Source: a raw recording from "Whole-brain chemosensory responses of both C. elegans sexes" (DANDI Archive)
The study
Adult C. elegans hermaphrodites and males (NeuroPAL strain with GCaMP6s in all neuronal nuclei) are held in the U-shaped trap of a microfluidic chip. Food, pheromone, odour, salt, osmotic and toxic cues flow past the nose in random order, 15 s each followed by 45 s of buffer, to compare chemosensory responses across the brain between the sexes.

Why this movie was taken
It is one recording of many in that collection, not chosen for what it shows, and may be uneventful. One adult hermaphrodite gets isoamyl alcohol 1:1,000,000 (weak odour) from 15.4 to 30.5 s, its first presentation in the recording, with buffer before and after. Left panel: whole field, head left (nose up), tail right, mid-body out of view; green is GCaMP6s (brighter means more calcium), magenta a calcium-insensitive red nuclear marker. Small specks along the body can be gut autofluorescence. Right panel: same head enlarged 2x, GCaMP6s alone in gray. Spinning-disk confocal, maximum projection of 23 planes, so depth is lost; 160 frames, 0 to 59.77 s; 0.4 µm pixels (left panel). Contrast is fixed; motion and bleaching are uncorrected; the picture may be rotated or mirrored. Neurons are not labelled by name.

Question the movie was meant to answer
Does GCaMP6s signal in head or tail nuclei change around the odour delivery, and if so where, when and in which direction?

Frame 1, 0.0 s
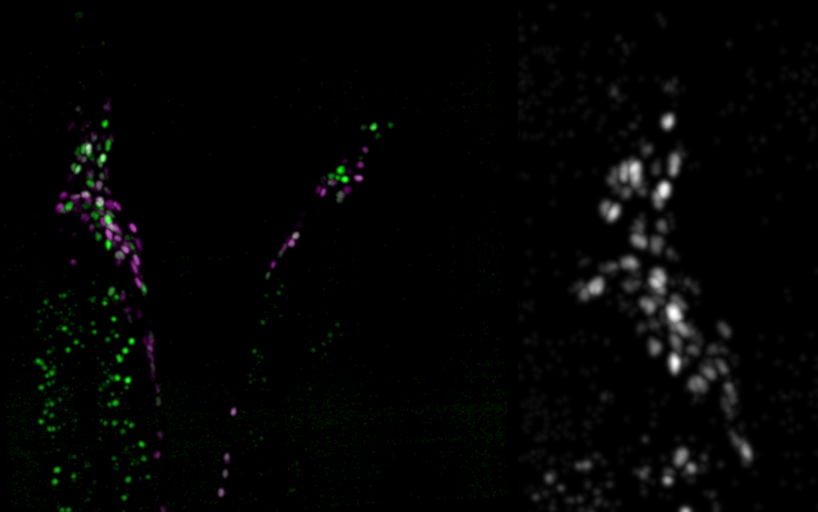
The head ganglia, ventral nerve cord and tail ganglia of this adult hermaphrodite are shown before odour, 15 s before the cue. Nuclei crowd in front of and behind a sparser zone, probably where the nerve ring's synaptic neuropil lies; a chain of cord nuclei runs back along the body, and another cluster marks the tail ganglia. The scattered specks in the mid-body are probably gut granules, not neurons.

Odour normally reaches ciliated amphid endings at the nose, while the cell bodies sit farther back. In other work, AWC detects isoamyl alcohol through cGMP signalling: odour closes its channels and lowers calcium, and removal produces a rebound; AWB and AWA can respond too (PMC8600271). AWC's glutamate release then inhibits AIY and excites AIB, biasing the worm between running and turning. So dilute a cue may engage few cells.

The two labelled signals need care. In another animal of this dataset given strong isoamyl alcohol, the signal labelled as the calcium-insensitive marker rises several-fold in single nuclei within seconds of odour onset or removal, while the signal labelled GCaMP6s follows more weakly. A passive marker cannot do that, so the labels are probably exchanged, or the marker channel at least carries calcium. I therefore read both. Nuclei that are bright only in the GCaMP-labelled signal may simply hold much static fluorophore. A response must appear as a change within the same nucleus, beyond spontaneous activity.

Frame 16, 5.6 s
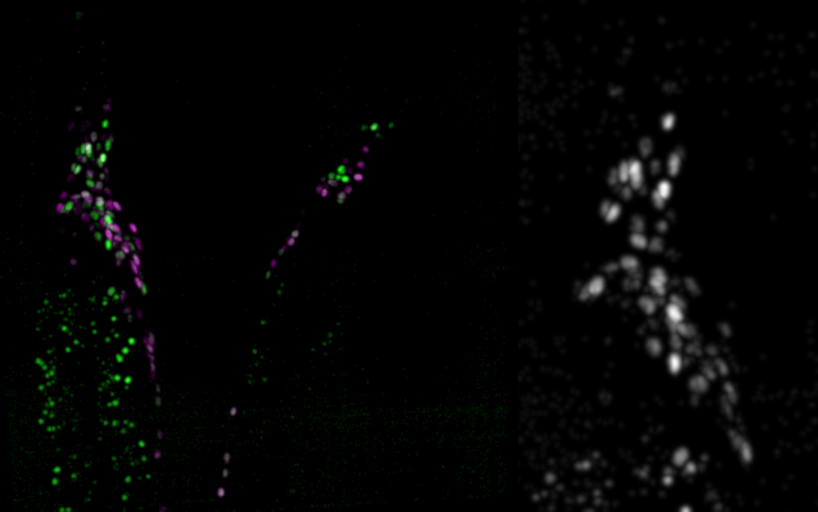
Two opposing sets of neurons are already at different activity levels, and the contrast in the cord is growing slowly, ten seconds before odour. In the signal labelled as the marker, which probably carries calcium, the more active set includes a nucleus beside the presumed ring, nuclei at the edges of the posterior head group and some cord nuclei. The less active set includes one of a close pair in front of the posterior group, a large round nucleus at its back, other cord nuclei and two at the front of the tail. From 0 to 5.6 s the close-pair and round nuclei lose about a third of their signal and the front-tail nuclei about a quarter, and the GCaMP-labelled signal falls in the same nuclei. Some cord nuclei of the active set gain about 15%.

Bleaching or a shift in depth would not move neighbours in opposite directions in head and cord at once. In other whole-brain recordings, restrained worms hold such opposed states without a timed cue, for example AVA against RME, linked to backward and forward movement (PMC13661047). These cells are not identified, so which command either set serves is unknown.

Most of the brightest GCaMP-labelled nuclei hold steady, which fits static fluorophore at least as well as tonic calcium.

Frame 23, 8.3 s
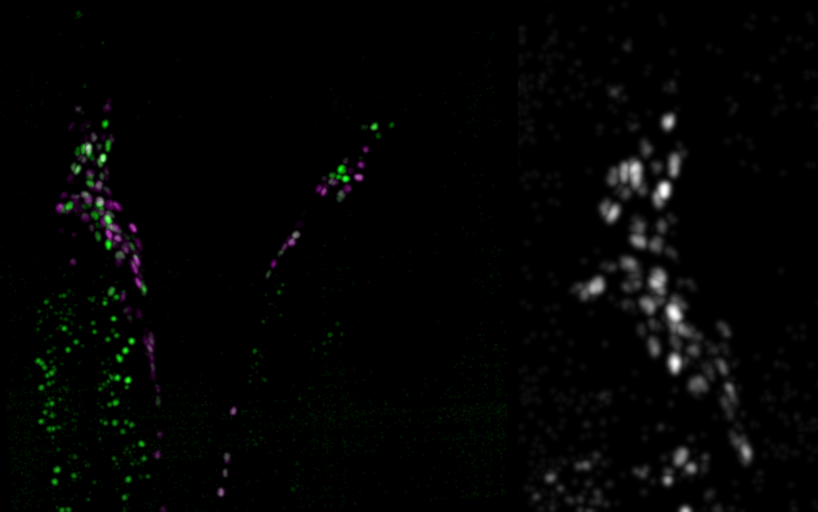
The nervous system begins to switch state, still seven seconds before odour. From about 7 s the nucleus beside the presumed ring loses roughly a third of its marker-labelled signal, and a dim nucleus beside the large round one at the back of the posterior group loses about 40%; both also fall in the GCaMP-labelled signal. Several edge nuclei of the posterior group fade with them, uncovering faint neighbours. One member of the close pair turns the other way and gains about half by 8.3 s, while its partner is unchanged.

Head movement is a poor explanation, because stable nuclei of the anterior head shift by less than 0.05 µm over these seconds and neighbours change in opposite directions. Calcium leaving one group of connected cells as it enters another fits better. Reciprocal inhibition and gap junctions are the likely basis, although the frames do not report either.

Most of the brightest GCaMP-labelled nuclei do not take part, nor do most nuclei of the tail ganglia. With no stimulus change in this interval, the switch is spontaneous as far as the recorded events show.

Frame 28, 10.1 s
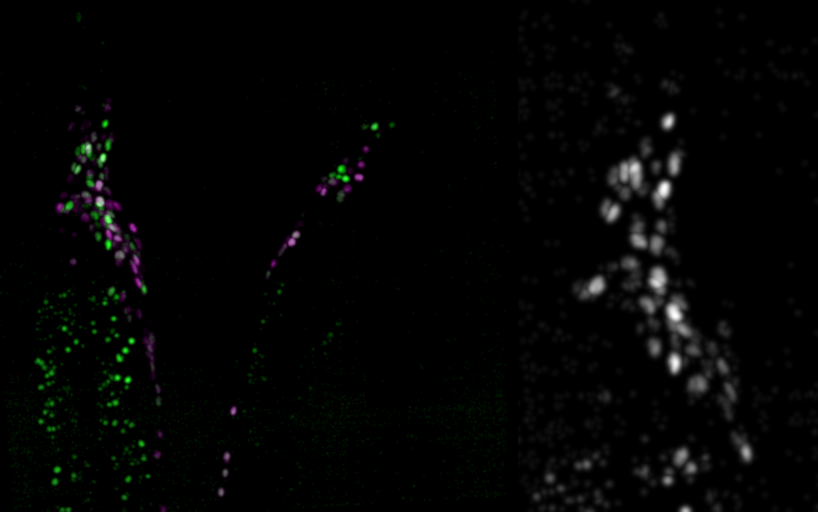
The brain-wide switch is now in full course, five seconds before odour. One nucleus of the close pair in front of the posterior head group climbs from 8.3 to 10.1 s by about 60% in both labelled signals, while its immediate partner stays flat. The bright nucleus just behind the pair and the large round one at the back of the group also rise, as do cord nuclei and the two nuclei at the front of the tail. Over the same seconds, the nucleus beside the presumed ring, edge nuclei of the posterior group and other cord nuclei fall.

The joint rise in the two signals does not mean a shift in depth. A projection through the whole stack is insensitive to small depth changes, and movement would not lift one set and lower another from head to tail. Calcium is the more likely cause, with the signal labelled as the marker carrying most of it.

The widely separated cells suggest a network state, such as the forward and backward command states known from other work (PMC13661047), spreading from head interneurons to cord motor neurons. The direction of that spread is a guess; odour plays no part in it.

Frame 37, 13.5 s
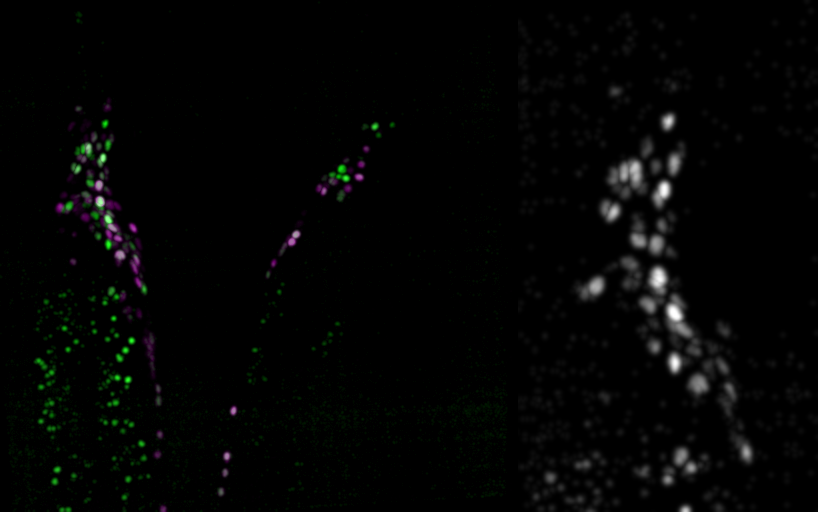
The nervous system settles into its new state about two seconds before odour. The bright nucleus just behind the close pair gains about a third in the GCaMP-labelled signal between 10.1 and 13.5 s, and the large round nucleus at the back of the posterior group gains about 45%; the close-pair member, posterior cord nuclei and front-tail nuclei rise with them. The opposing set keeps falling: an outer posterior nucleus loses about 40% of its marker-labelled signal, and the nucleus beside the presumed ring and one of the posterior cord nuclei each lose about a quarter.

This exchange involves 36 tracked nuclei, 19 falling and 17 rising, and most pass halfway at around 9 to 10 s. Uniform bleaching cannot lift half of them, and the slight drift of the head is too small and smooth to explain opposite changes in neighbours.

Most of the brightest GCaMP-labelled nuclei and most of the tail ganglia stay out of the switch. The brain is therefore not quiet when odour arrives; it has just changed state, and late members are still drifting. Only a departure from those drifts would suggest a sensory response.

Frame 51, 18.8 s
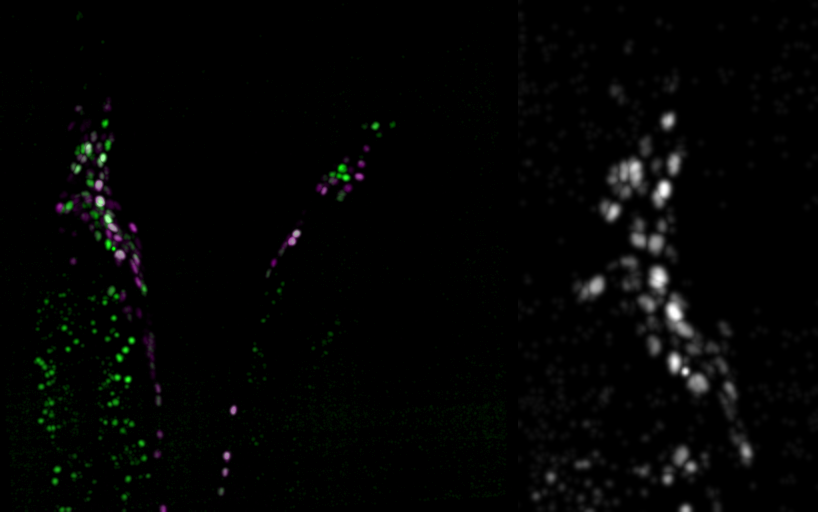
The odour has now been flowing for about 3.4 s, yet no nucleus responds clearly, and the network keeps the state it entered before onset. The close-pair member and the bright nucleus behind it stay high, and the outer posterior nuclei and the nucleus beside the presumed ring stay low. A few cells continue earlier trends across onset, such as a rising cord nucleus and a falling outer posterior nucleus, but they do not change course at 15.4 s. About as many nuclei change by a quarter here as in quiet seconds without a cue.

A strong response should have been visible: in another animal given isoamyl alcohol at 1:100, one nucleus rose about fivefold within five seconds of onset in the marker-labelled signal. At 1:1,000,000 few receptors may be engaged, and an AWC-type fall in a dim or overlapped nucleus is easily missed, so silence does not show that the odour went undetected.

A small, sharp spot between two nuclei at the back of the posterior group is present only at 18.8 s. It is much smaller than a nucleus, so it is probably a fluorescent speck or detector event.

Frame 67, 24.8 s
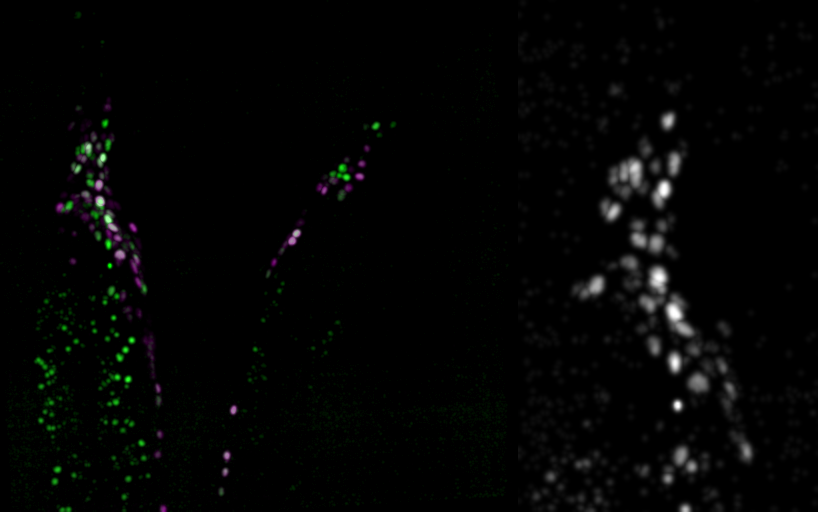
About 9 s into the odour, the network holds its state, but the nucleus beside the presumed ring has begun a calcium rise. It starts at around 20 s, some five seconds after onset, and by 24.8 s its marker-labelled signal is about 2.6 times the 18.8 s level, with a 40% gain in the GCaMP-labelled signal. A dimmer nucleus in the posterior group rises alongside it, by about three quarters. One anterior cord nucleus keeps climbing, a trend that began before odour.

Two cells rising together late could be reporting a slow effect of odour relayed through interneurons, or spontaneous activity. The delay is longer than the first responses to strong odour in another animal, which makes a direct sensory response less likely. Neither cell is identified.

Most other nuclei stay level, including the close pair, the bright nucleus behind it and most of the tail ganglia, so no brain-wide switch accompanies the first 9 s of odour. The spot seen at 18.8 s lasted one frame, and a similar one at 24.8 s lies where no nucleus was visible, so both are probably specks or detector events.

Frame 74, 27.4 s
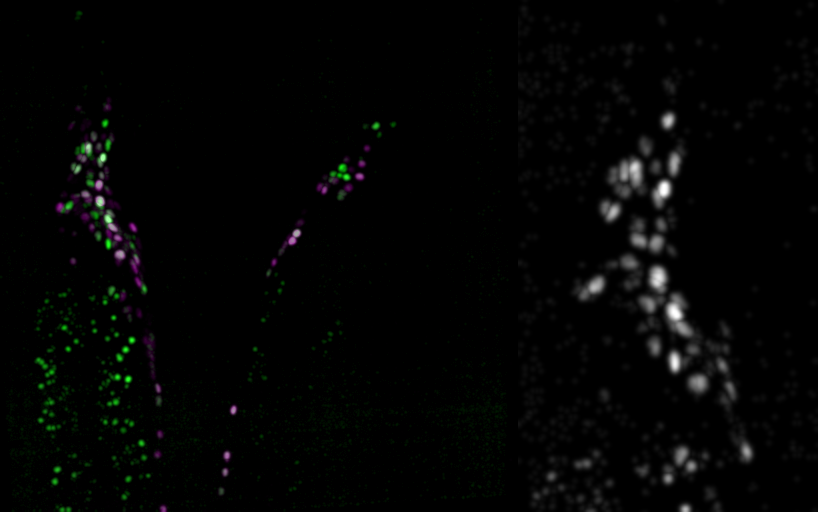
Twelve seconds into the odour, the nucleus beside the presumed ring keeps gaining calcium while the rest of the network holds its state. Its marker-labelled signal rises by another third between 24.8 and 27.4 s and its GCaMP-labelled signal by about 10%. The dimmer companion in the posterior group climbs by about 30%. The slow, parallel rise suggests shared network input rather than brief sensory transients.

The close-pair member and the bright nucleus behind it remain high, outer posterior nuclei remain low, and most of the tail ganglia stay level. Nuclear indicators are slow, but a large odour-evoked change in any clearly visible nucleus should have emerged by now. The remaining possibilities are a weak response, one confined to dim or overlapped nuclei, or this late rise in two unidentified cells.

The sharp spot behind the posterior group is gone within one frame interval, too fast for a GCaMP6s transient to decay, which strengthens the case against a neuron.

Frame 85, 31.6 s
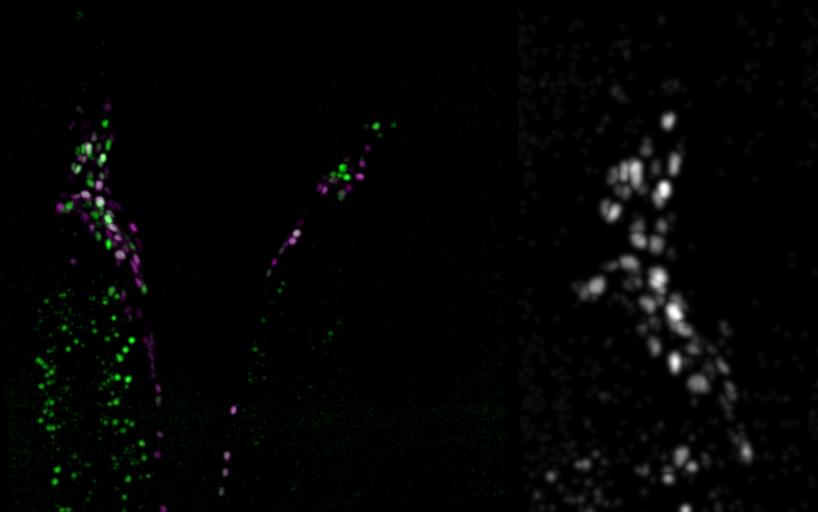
The network starts to switch back at around the end of the odour. The nucleus beside the presumed ring, rising since about 20 s, approaches its peak with a further 50% gain in the GCaMP-labelled signal by 31.6 s. From roughly 29 s the opposing set begins to lose calcium: a posterior cord nucleus is down by about 15% and the brightest posterior head nucleus by about 10% by 30.4 s, and both by about a quarter by 31.6 s. A dim nucleus beside the large round one takes off in the other direction at about 31 s.

These first falls precede the scheduled return to buffer at 30.5 s by a second or more, so removal cannot have started them. It could still have hastened the steeper changes that follow. The same cells switched in the opposite direction before odour, which shows that the network can change state without a cue.

The nucleus that takes off after removal has the timing expected of an off-response, but it also belonged to the set that was active at the start. Membership of that set is the simpler explanation.

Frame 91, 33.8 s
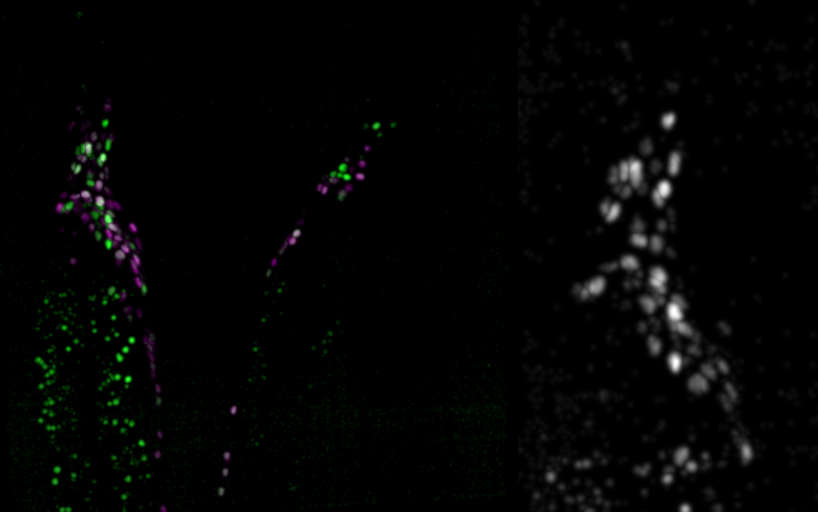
The network switches state through the first 3 s after scheduled odour removal. The dim nucleus beside the large round one at the back of the posterior group rises at least 2.5-fold in both labelled signals between 31.6 and 33.8 s. Outer and lateral posterior nuclei and one of the posterior cord nuclei rise with it. Meanwhile the close-pair member, the bright nucleus behind it, the round nucleus and an opposing group of cord nuclei fall; the bright nucleus loses about a fifth of its GCaMP-labelled signal. Most members pass halfway at around 33 to 34 s.

The head stays in place, and neighbours change in opposite directions, so movement in depth does not explain this. It is the pre-odour switch run in reverse, with the same two sets of cells.

Removal may have contributed: in other work AWC's inward current begins about a second after isoamyl alcohol is removed (PMC8600271), and AWC can drive turning circuits. But some cells began to fall before 30.5 s, and no nucleus can be named as AWC. One coincidence cannot separate an odour effect from a spontaneous switch. Most of the tail ganglia hold steady.

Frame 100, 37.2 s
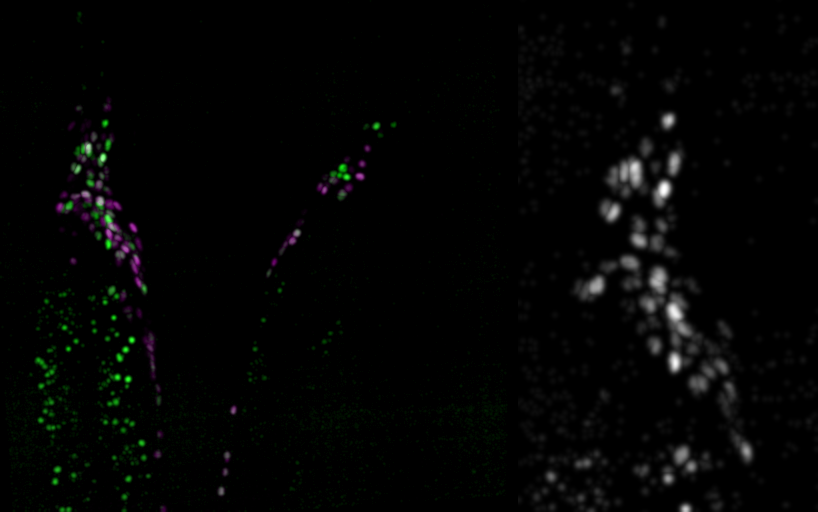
Nearly 7 s after scheduled odour removal, the network has largely completed its switch and resembles the state it held at the start. Outer posterior nuclei and cord nuclei of the active set gain 70 to 80% in the marker-labelled signal between 33.8 and 37.2 s. The close-pair member loses about 30% in both signals while its partner does not fall, and the large round nucleus loses about 30% of its marker-labelled signal and 14% of the other. The two nuclei at the front of the tail now fall clearly as well.

The round nucleus looks two-lobed because it dims while the nucleus beside it stays bright, so both become distinguishable. That is what opposite calcium changes in overlapped neighbours should produce; a movement in depth is not needed.

The nucleus beside the presumed ring begins to decline, by about a fifth in the GCaMP-labelled signal, before the rest of its set. Most of the brightest GCaMP-labelled nuclei and of the tail ganglia stay level, so the switch involves particular cells rather than all neurons. No separate rebound stands out above it.

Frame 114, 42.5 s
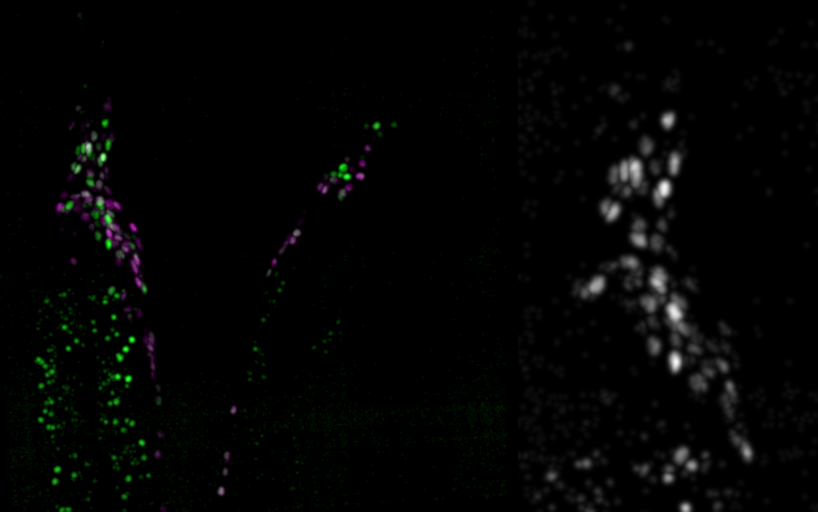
Twelve seconds after scheduled odour removal, the network stays in its start-like state, but some of its active cells are already fading. The nucleus beside the presumed ring loses about a quarter of its marker-labelled signal between 37.2 and 42.5 s, and the dim nucleus beside the round one loses more than a third. Outer posterior nuclei and cord nuclei of the same set are still holding or gaining. Their opponents continue to fall: the close-pair member drops by about 30% and the round nucleus by about 35%.

These active cells therefore do not follow one clock. The ring-side and round-side cells also faded ahead of others in the pre-odour switch, so they may run early in the cycle; slow calcium clearance or adaptation could contribute.

Uniform bleaching or a change in depth would not spare the cells that are rising. Most of the tail ganglia stay level, and no separate delayed rebound appears in a clearly visible nucleus. A weak response in a dim or overlapped nucleus remains possible.

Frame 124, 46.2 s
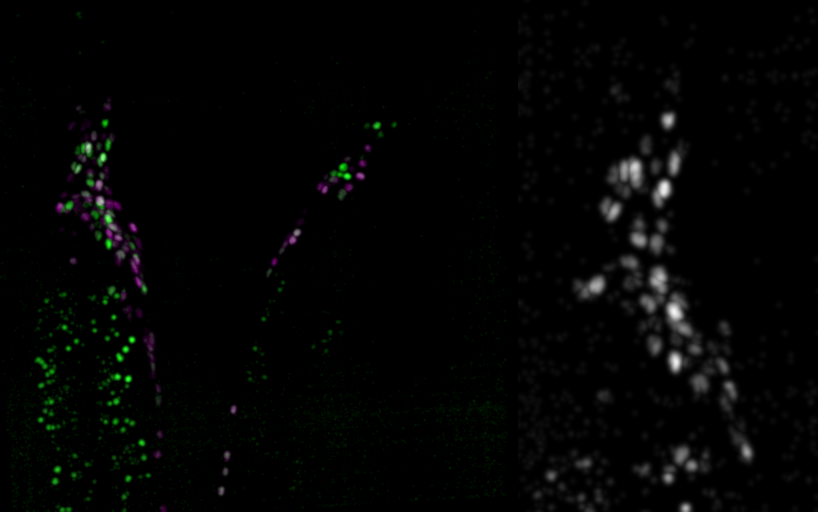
The network begins another switch at about 44 to 45 s, now in plain buffer some 14 s after scheduled odour removal. The close-pair member more than doubles its marker-labelled signal between 42.5 and 46.2 s and gains nearly 80% in the GCaMP-labelled signal, while its partner stays level. The bright nucleus behind the pair, the round nucleus and the front-tail nuclei start to rise. The nucleus beside the presumed ring, the dim one beside the round nucleus, outer posterior nuclei, cord nuclei and one cell in the tail cluster fall together, several by a third or more.

This is the same exchange as the pre-odour switch, in the same direction. Joint change in both labelled signals is expected if each carries calcium; movement in depth would not change members of a close pair so differently.

With no cue near this time, the switch is most simply spontaneous, although a slow after-effect of odour cannot be excluded from one trial. The isolated nucleus behind the posterior group does not change beyond noise.

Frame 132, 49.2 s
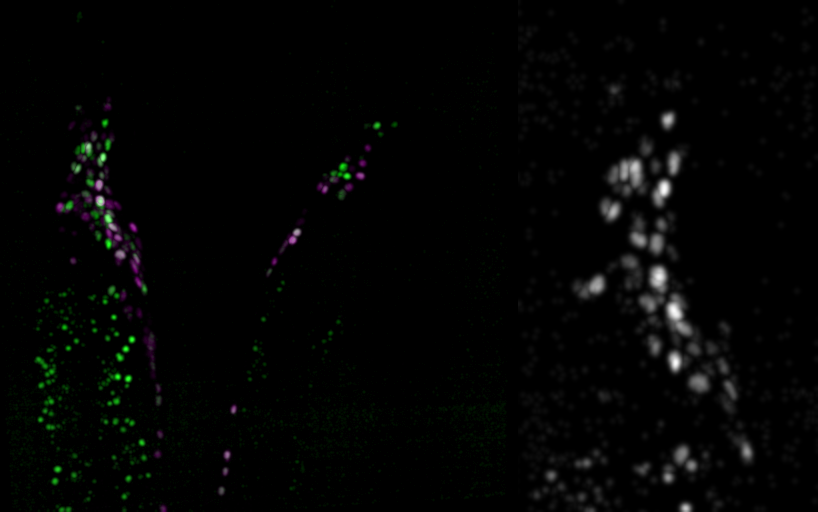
The network completes its switch almost 19 s after scheduled odour removal. Between 46.2 and 49.2 s, the large round nucleus at the back of the posterior group nearly doubles its marker-labelled signal and gains more than a third in the GCaMP-labelled signal, regaining a full outline as it outshines its neighbour. The bright nucleus behind the close pair gains more than 40%, and posterior cord nuclei and front-tail nuclei rise strongly. Outer posterior nuclei and their partners in the cord keep falling.

The head does not shift at about 47.7 s: stable anterior nuclei stay within 0.05 µm of their place. The change is also spread over several seconds rather than one frame interval, with most members halfway between about 45 and 48 s. Opposite calcium changes in two connected sets explain the altered outlines better than movement.

The nucleus beside the presumed ring falls with its set and is now low. The isolated nucleus behind the posterior group is unchanged, and most of the tail ganglia stay level. No late rebound stands out.

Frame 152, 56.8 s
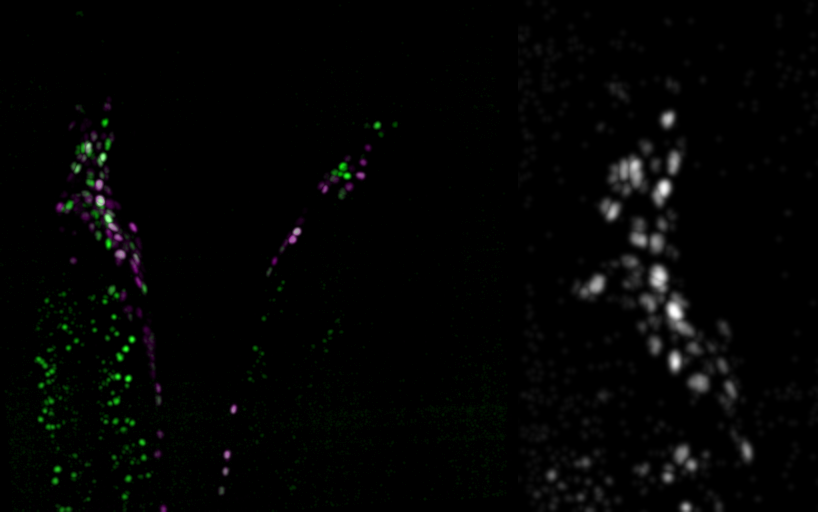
The nervous system holds the state it reached by about 49 s, now more than 26 s after scheduled odour removal. The close-pair member, the bright nucleus behind it, the large round nucleus and the front-tail nuclei stay high, while the outer posterior nuclei stay low or fall further. One anterior cord nucleus climbs to nearly twice its level at 49.2 s, as it also did late in the earlier period of this state.

The round nucleus keeps its full outline because its calcium remains high relative to its neighbour. A lasting state of this kind is characteristic of command and motor circuits in other whole-brain recordings (PMC13661047), and here it persists without a stimulus.

The nucleus beside the presumed ring stays low until the end of this interval, but a dimmer nucleus in the posterior group, its companion during the odour, begins to rise at around 54 s and nearly doubles by 56.8 s.

No visible nucleus has shown a convincing change at odour onset. The switch near removal began slightly too early to be assigned to it, and one weak presentation cannot show that the worm failed to detect the odour.

